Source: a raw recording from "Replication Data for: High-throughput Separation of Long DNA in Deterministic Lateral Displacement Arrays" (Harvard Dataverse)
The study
The authors drive purified, dye-stained DNA of different lengths by pressure through PDMS micropillar arrays (deterministic lateral displacement), varying concentration and flow speed. There are no cells or enzymes; transport is passive.

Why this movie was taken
It is one of many recordings, each at one pressure, used to measure how DNA is distributed across the channel. Here 5 kbp fragments at 327 µg/mL (the higher of two concentrations) run at a listed 20 mbar, about 110 µm/s mean speed in the gaps, in 5x TE with 3% beta-mercaptoethanol and Pluronic, at 22 C. The view is the array outlet region; sample is fed in along one side, next to DNA-free buffer. Flow is inferred to run bottom to top. Grey is widefield fluorescence of YOYO-stained DNA; pillars are unstained (pitch about 18 µm, gaps 2.8 µm, row shift 1/50). 10x, 1.6 µm/pixel. 220 consecutive frames, 101.7 ms apart (exposure 100 ms), from 18.82 to 41.10 s of a 60 s recording; flow start unknown. Flow covers over half a pitch per frame, so moving DNA is blurred and apparent pattern motion may be aliased. Fixed contrast, gamma 0.7, light smoothing; brightness is not comparable between movies.

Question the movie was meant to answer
Where across the channel does the DNA lie at the outlet under these conditions, and does that distribution change over time?

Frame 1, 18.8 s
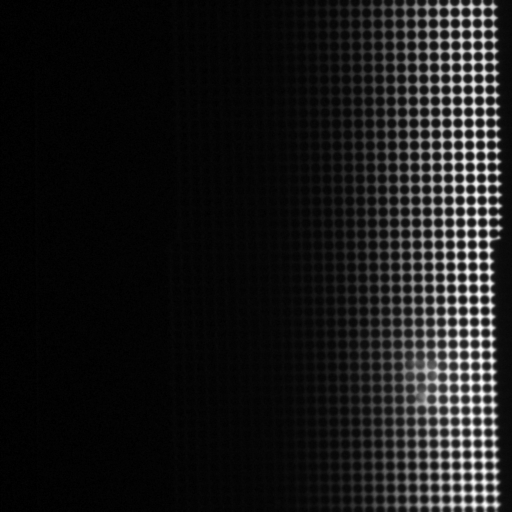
The system is purified 5 kbp DNA, stained with YOYO and pushed by pressure between PDMS pillars. Nothing here is alive, so flow, diffusion, steric contact and coil–coil interactions must do all the sorting. Each row is offset by 1/50 of a pitch. In such arrays, small objects zigzag with the flow, while objects above a critical size are bumped along the tilted pillar columns. The standard empirical formula (PMC7770818) puts that size near 0.6 µm here, and a relaxed 5 kbp coil is probably a little smaller. At 327 µg/mL the coils are probably near their overlap concentration: much longer lambda DNA at 400 µg/mL was put at about four times overlap (PMC10893274), and shorter coils overlap only at higher concentration. They may therefore not behave as fully isolated particles. The recording tests where they exit and whether that position holds.

At 18.8 s, flow is presumably already under way. DNA is concentrated in the gaps along one side wall and thins gradually over many columns, leaving the far side nearly empty. If flow runs as inferred, the columns lean downstream toward that DNA-poor side, so most DNA has not been carried across. The broad slope suggests mixed paths or dispersion rather than a sharply displaced band. The DNA looks continuous along the flow, without clear bands, although blur hides single molecules. In one small patch the pillars look hazy, perhaps from damaged pillars or trapped DNA.

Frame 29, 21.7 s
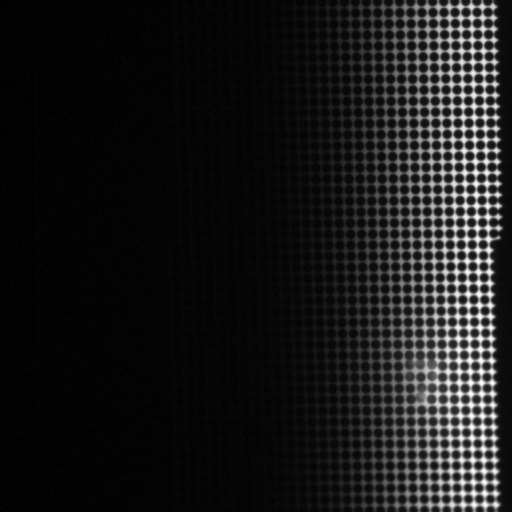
The DNA stream holds its lateral position while flowing toward the outlet. Faint brightness fluctuations travel steadily downstream in the inferred direction, so the still pattern is a moving stream and not stagnant DNA. They advance at about 45 µm/s in the dense lanes beside the wall, but at about 100 µm/s in the dilute flank. All lanes share roughly the same pressure drop, so the concentrated DNA probably slows its own lanes by making the solution more viscous. The side wall itself should slow only the nearest lane or two.

Over these 2.9 s the dense DNA has therefore moved about 125 µm and the flank about 280 µm, a sixth and a third of the visible length. No band splits away and no front advances into the DNA-poor side, but most DNA in view has not yet been replaced, so slow drift remains possible. Diffusion would blur little here: a free 5 kbp coil probably spreads only a few micrometres in 3 s, well under one pitch, so the broad slope was likely built up along the array upstream.

The hazy patch stays on the same pillars without growing or shedding material. That fits a fixed defect or stuck DNA rather than a passing aggregate, and the DNA around it shows no clear diversion.

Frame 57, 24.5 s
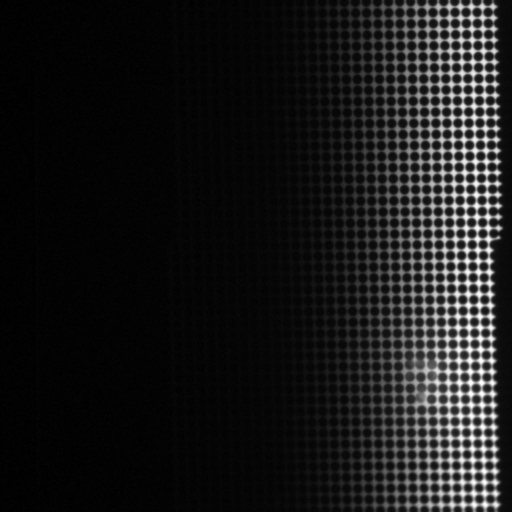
The DNA keeps leaving along the same lanes, still densest near the side wall and fading over the same columns, with no front, band or wave at this sampling. The dense lanes continue at roughly 50 µm/s and the dilute flank at about twice that. Since 18.8 s, DNA has thus advanced about 260 µm beside the wall and about 550 µm in the flank, a third and two-thirds of the visible length. This strengthens the case for a steady distribution, although slow drift remains possible.

The wall steps outward partway along the view, where the tilted columns open a new lane beside it. DNA enters this lane within a few rows: the first space is only about 60% as bright as the densest lane, but the lane then levels off near 90%. Most coils therefore appear to follow the fluid into it. Complete bumping should have left it depleted, and the remaining deficit would fit a weak push away from the wall. Over the visible length, even perfect bumping would shift DNA sideways by only about one column, so the broad slope must mostly reflect sorting and dispersion upstream.

The hazy patch is unchanged, still fitting a fixed defect or stuck DNA.

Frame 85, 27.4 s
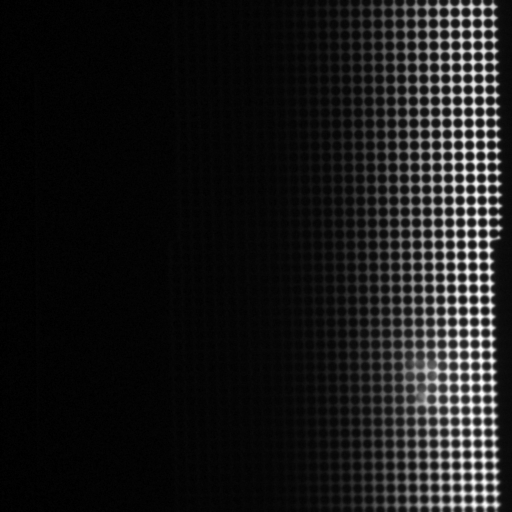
The DNA stream keeps its position through 27.4 s. Coils remain most concentrated near the side wall and thin over the same columns, and the points where concentration falls to a half and a tenth of its peak have moved by less than a micrometre. The DNA-poor side has not dimmed. Signal is instead about 1–2% higher than at the start in nearly every lane, too little and too uniform to count as a sideways shift. No front or band appears at this sampling.

The fluctuations still move at about 45 µm/s in the dense lanes and 110 µm/s in the dilute flank. By now the flank has travelled roughly the full visible length, so nearly all of its DNA has been replaced since 18.8 s, while the dense DNA has advanced almost half that distance. A new set of coils has reproduced the same dilute flank, which fits an evenly fed stream, though slower lateral changes remain possible.

The hazy pillars neither grow nor shed material, so they show no sign of progressive clogging.

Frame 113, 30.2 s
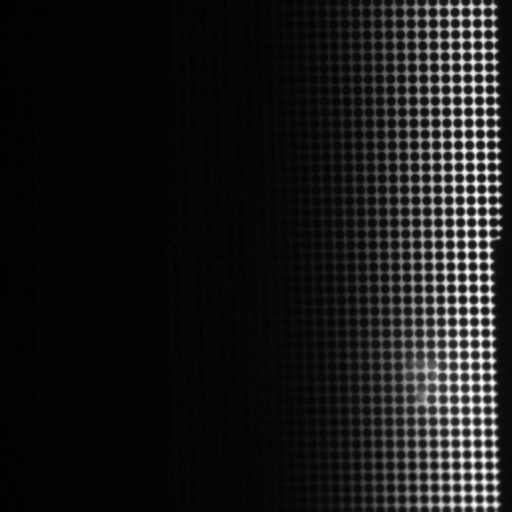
The DNA stream still hugs the side wall, and neither its position nor its dilute flank is thinning. Flank, shoulder and dense lanes are all about 1–2% brighter than at 18.8 s, and the lateral profile has not moved by even a micrometre. The small rise has no edge travelling along the flow, so it does not look like a plug of richer or poorer DNA passing through.

A shift in the balance between sample and buffer streams would move the boundary sideways, brightening some lanes at the expense of others, and nothing of that kind is seen. A shared rise could come from a slightly richer supply of DNA, but lamp or focus drift would look the same, and the movie cannot separate them. Bleaching alone would dim the signal rather than raise it. With the dilute flank now refreshed more than once and the dense lanes by nearly two-thirds, the distribution looks steady.

The hazy pillars keep their shape and position, so the local defect is not growing.

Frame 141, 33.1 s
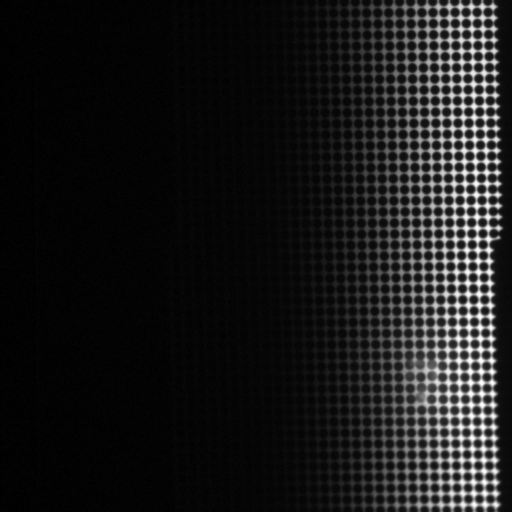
The DNA stream keeps its lateral profile through 33.1 s, with coils still densest near the side wall and the dilute flank undiminished. The concentrated lanes continue at roughly 50 µm/s and the flank at about 100 µm/s. Dense DNA has now advanced about 650 µm since 18.8 s, four-fifths of the visible length, without bringing in a new distribution.

No bands or waves form in the concentrated lanes. Their passing brightness fluctuations amount to less than about 1%, so the DNA is carried as a smooth stream. In other pillar-array work, lambda DNA at 400 µg/mL forms large waves, helped by a relaxation time of 1.43 s (PMC10893274); in triangular-pillar arrays such waves began only at Deborah numbers above about 100 (PMC10603618). Relaxation shortens steeply with length, so 5 kbp coils probably recover within some 10–20 ms, giving a Deborah number well below 1 here. They should mostly recoil between pillars, storing too little elastic stress to disturb the stream.

The hazy pillars remain unchanged, so the local obstruction, if there is one, is not growing.

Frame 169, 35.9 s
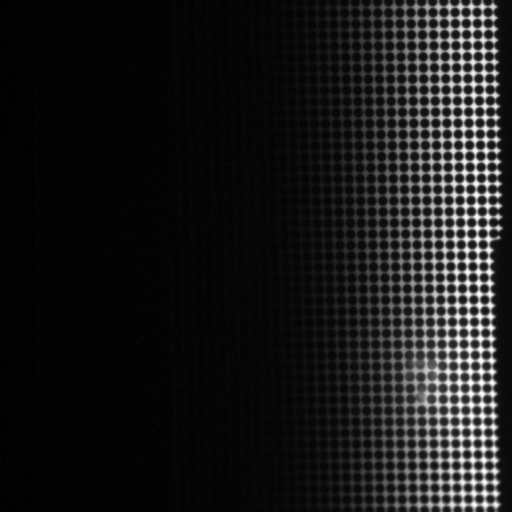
The DNA stream remains essentially steady through 35.9 s. Coils are still most concentrated near the side wall and thin over the same columns, with the profile unmoved and the flank no dimmer. Dense DNA, travelling at about 50 µm/s, has covered close to the full visible length since 18.8 s, and the flank about twice that length. Most coils now in view therefore entered after the recording began. Their arrival in the same lanes suggests a stable feed and stable sorting upstream.

The hazy patch looks more like pillar damage than trapped DNA alone. Several of its pillars sit 2–3 µm out of line, all displaced downstream, and signal fills their outlines, as if they lean with the flow or have detached and DNA solution passes above or beneath them. The steady haze also fits renewed DNA, since stuck, continuously lit DNA might fade, though that is weak evidence. The lanes downstream show no lasting wake, so any leak there barely alters the lateral distribution.

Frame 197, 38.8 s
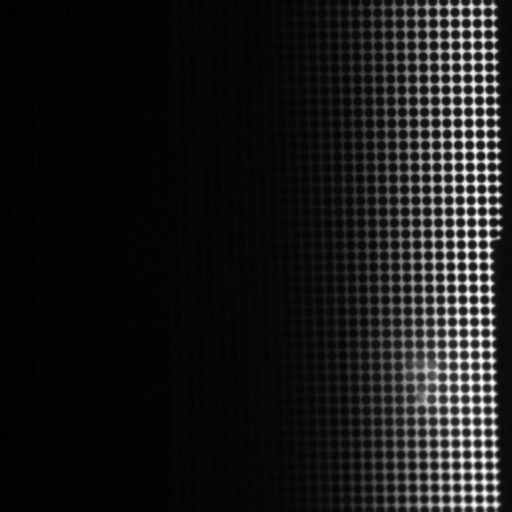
The DNA stream keeps the same outlet distribution through 38.8 s. Coils stay concentrated in the lanes near the wall and thin over the same columns, with no dimming of the dilute flank. At the measured speeds, the dense DNA has now been replaced about once since 18.8 s and the flank more than twice. That makes a steady distribution the best reading so far.

The breadth of the flank says something about transport upstream. DNA signal falls from 90% to 10% of its peak over nine to ten columns, about 165 µm. In faster recordings of the same dataset the fall is steeper, about five columns at 100 mbar, with tenfold less DNA, and about four at 500 mbar. Slow flow leaves coils longer to wander, so diffusion along the array is a likely contributor. Free 5 kbp coils, at perhaps 1.5–2 µm²/s, would need 15–20 minutes to spread this far. If the DNA spends less time than that in the array, partial bumping, coil–coil interactions or a blurred inlet boundary must add to it.

The hazy pillars are unchanged, still consistent with stable local damage.

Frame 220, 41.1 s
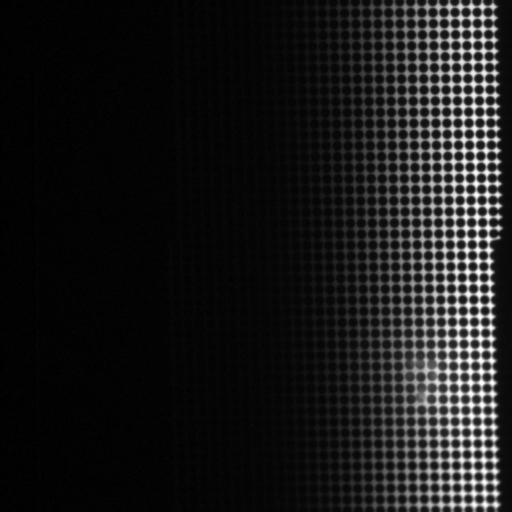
The DNA stream ends the interval as it began, with coils densest in the few lanes nearest the side wall and thinning over the same columns. Concentration still falls to half about seven columns from the wall and to a tenth about thirteen columns away, positions that have moved by less than a micrometre since 18.8 s. Signal has risen by only about 1–3%, in dense and dilute lanes alike, which a slightly richer feed or lamp drift could explain. No front or wave is visible. Over 22 s, the DNA in the dense lanes was replaced slightly more than once and that in the dilute flank nearly three times, so the outlet distribution is essentially steady. Drift over minutes remains untested.

About four-fifths of the DNA signal lies within eight columns of the wall, so few coils were carried fully along the tilted columns. This fits a coil near or below the critical size, with a minority perhaps displaced partway. Without the inlet profile, partial bumping cannot be separated from diffusion or from the width of the original sample stream.

The hazy pillars stay fixed, with no sign of growing blockage.

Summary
Pressure drives dye-stained 5 kbp DNA coils between pillars whose columns tilt, along the flow, toward the DNA-poor side. In such arrays, coils above a critical size follow the tilt, while smaller ones zigzag and keep their average lateral position. From the first frame (18.8 s), DNA is most concentrated in the few lanes nearest one side wall and thins gradually: to half by about seven columns, a tenth by about thirteen and 1% by about nineteen. Most coils have therefore not been carried across. That fits relaxed coils near or below the roughly 0.6 µm critical size, perhaps with a minority partly displaced.

The distribution then holds. Faint fluctuations show the DNA moving downstream at about 50 µm/s in the dense lanes and 105 µm/s in the dilute flank, so DNA in view was replaced slightly more than once and nearly three times respectively, and new coils took the same lanes. Signal rose by about 1–3% in dense and dilute lanes alike, with no sideways shift. No front, band or wave appeared, and a small patch of hazy pillars stayed fixed throughout.

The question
The movie answers most of the question. Where the DNA lies is clear: every frame, from 18.8 to 41.1 s, has it concentrated beside the side wall, with a dilute flank fading toward the nearly empty far side. Over these 22 s the distribution is steady, its half-concentration point moving by less than a micrometre; compare 18.8, 30.2 and 41.1 s. Drift over minutes is untested, and the slight rise in signal cannot be separated from lamp or focus drift. The frames cannot show how much lateral displacement the array caused, because the inlet profile is missing, and out-of-focus light and uneven illumination limit exact concentrations.

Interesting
First, DNA moves about half as fast in the dense lanes as in the dilute flank. Concentrated DNA probably makes the solution more viscous and slows its own lanes. The difference is clear, its cause likely but untested. Tracer beads added to dilute and concentrated samples at the same pressure would test it.

Second, the DNA has a broad flank rather than a sharp edge, about nine to ten columns here against about five or fewer in faster recordings of the same dataset. Longer time for diffusion fits this; partial bumping, coil–coil interactions or a wide inlet stream could contribute. Inlet and outlet profiles at several speeds, with a small dye for comparison, would separate these.

Third, DNA enters the new lane opened at the wall step within a few rows and levels off near 90% of the densest lane. Fully bumped coils should leave that lane depleted, so most coils probably follow the fluid into it. Longer DNA as a bumping control would test it.

Fourth, a few hazy pillars sit 2–3 µm downstream of their proper places. Hazy pillars with the same arrangement appear in other recordings of the dataset, at both DNA concentrations, where DNA reaches them, which favours leaning or detached pillars over stuck DNA. Confocal sections would show any gap.

